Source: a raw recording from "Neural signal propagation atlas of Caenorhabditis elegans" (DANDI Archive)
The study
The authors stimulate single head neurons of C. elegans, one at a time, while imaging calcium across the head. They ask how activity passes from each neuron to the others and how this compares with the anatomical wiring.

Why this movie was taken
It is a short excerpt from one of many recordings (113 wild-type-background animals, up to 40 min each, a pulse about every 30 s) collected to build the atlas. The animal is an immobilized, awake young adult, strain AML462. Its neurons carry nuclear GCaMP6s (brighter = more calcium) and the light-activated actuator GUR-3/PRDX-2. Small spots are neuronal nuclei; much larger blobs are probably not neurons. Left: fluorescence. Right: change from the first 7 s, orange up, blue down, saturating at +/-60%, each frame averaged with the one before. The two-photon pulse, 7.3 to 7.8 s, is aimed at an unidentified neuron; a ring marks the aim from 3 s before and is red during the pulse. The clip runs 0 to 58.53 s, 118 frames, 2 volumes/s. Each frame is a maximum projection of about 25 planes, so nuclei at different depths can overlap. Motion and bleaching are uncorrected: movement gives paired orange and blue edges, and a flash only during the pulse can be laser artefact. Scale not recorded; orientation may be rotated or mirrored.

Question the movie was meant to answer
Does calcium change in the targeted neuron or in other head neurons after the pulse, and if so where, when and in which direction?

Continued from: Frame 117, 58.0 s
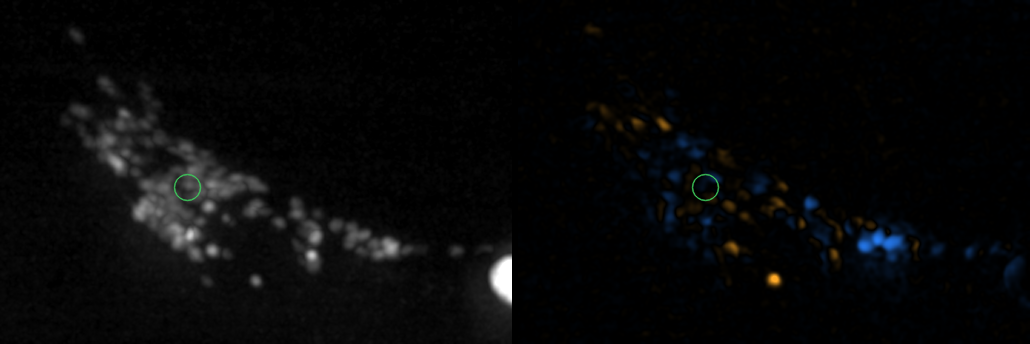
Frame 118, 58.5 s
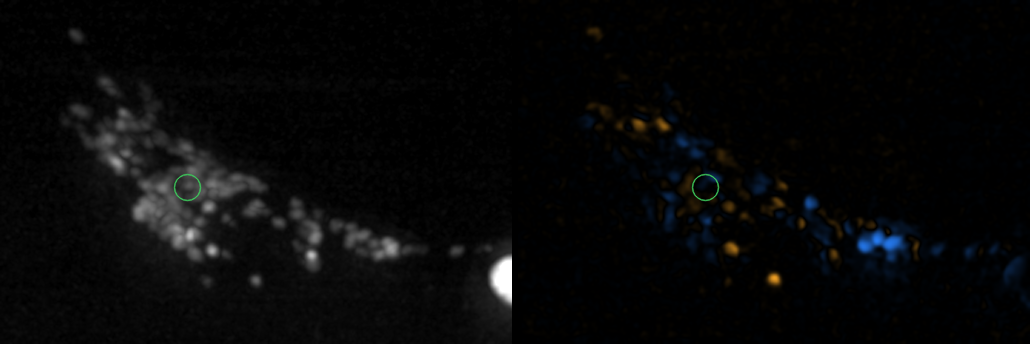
The head nervous system ends the clip with the targeted neuron, or the one overlapping it, probably at resting calcium: its nucleus is slightly below baseline, no lower than the general dimming of the head would give. The weak rise along the target's anterior side is a little stronger, but it lies outside the nucleus and is no larger than the flicker there throughout the clip, so it is not renewed excitation.

Two compact spots just behind the target are modestly raised, but they are not the two nuclei of the row that were raised at 54.5 s; of those, one keeps a rise of about 25 to 30% and the other is near baseline. The new spots appeared only in the last two seconds, in a place where nuclei shift easily, and are not demonstrated followers. The nucleus at the posterior edge of the ganglia is more compact now, and a modest calcium rise is possible there.

The isolated nucleus dims but stays about 50% above baseline, the anterior pair is still raised, and the dimming nuclei of the posterior cluster are at their lowest. These look like slow, probably spontaneous states. The target's delayed, since-faded rise remains the best candidate response, and this single trial cannot prove the pulse caused it.

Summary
Worm head neurons signal largely by graded voltage, passing activity through synapses, gap junctions and neuropeptides. Here nuclear GCaMP6s reports the slower calcium that follows, and GUR-3/PRDX-2 lets light excite one neuron. During the pulse (7.3 to 7.8 s) the target flashed about 45% in one volume and was back below baseline at 8 s, so this was most probably laser light. From about 16 s the target, or a neuron overlapping it in depth, gained calcium, held 55 to 60% above baseline from 23 to 30 s, fell slowly and was at baseline by 50 s. A small separate nucleus at its posterior edge climbed alongside, peaked later (about 60 to 85% at 35 to 40 s) and cleared by about 53 s. An anterior pair of nuclei rose slowly from about 22 to 26 s and stayed raised; an isolated nucleus rose to double its brightness by 42 s. Three nuclei of the posterior cluster, probably retrovesicular ganglion or anterior cord neurons, dimmed from before the pulse until the end. Brief local movements at 35, 39.5 to 41.5 and 52 to 54 s mimicked other changes.

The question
The movie answers partly. Calcium probably rises at the targeted site, but late: it starts about 8 s after the pulse, is strong at 20 to 30.5 s, and is gone at 50 s. In another animal of this dataset an aimed neuron also flashed only during the pulse and then climbed slowly, so such a delay does not exclude the actuator; possible overlap and a single trial leave the cause unproven. The small adjoining nucleus is the best candidate follower: it lies at a different depth, and its average peaks 5 to 10 s after the target's plateau. The posterior edge of the aim point and a nucleus just behind it rise 20 to 30% within about 2 s of the pulse, which is suggestive but weak. The anterior pair and the isolated nucleus rise without a tight link in time to the pulse. The clearest fall, in the posterior cluster, began before stimulation and did not steepen at it, so it cannot be attributed to it.

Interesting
1. Three neighbouring nuclei of the posterior cluster fade together to about 40% of their starting brightness, nearly exponentially with a time constant of 16 to 21 s, while a bright neighbour loses under 10%. Bleaching or drift cannot be that selective, so falling calcium is likely; they may lose a shared drive, as when a motor state ends. Identify the cells with NeuroPAL and record premotor interneurons such as AVA alongside.

2. The isolated nucleus, across the head from the cord line and so probably lateral or dorsal, stays bright for more than 20 s and surges twice, near 43 and 54 s. With the anterior pair it could reflect spontaneous long-lasting depolarization or slow peptide input. The rises are likely real; their origin is unknown. Compare unstimulated recordings and repeated pulses, then unc-31 mutants, which impair dense-core vesicle release.

3. Nuclei around the gap behind the ganglia are briefly displaced three times, and at 53.5 s they close in on it from both sides while the cord stays still. A contraction of the pharynx or head muscle despite immobilization is plausible; confidence is moderate. The alternating brightness of neighbouring nuclei is different: it is present before the pulse and in other animals, and probably reflects slight changes in sampled depth. Track nuclei in three dimensions while imaging muscle calcium.

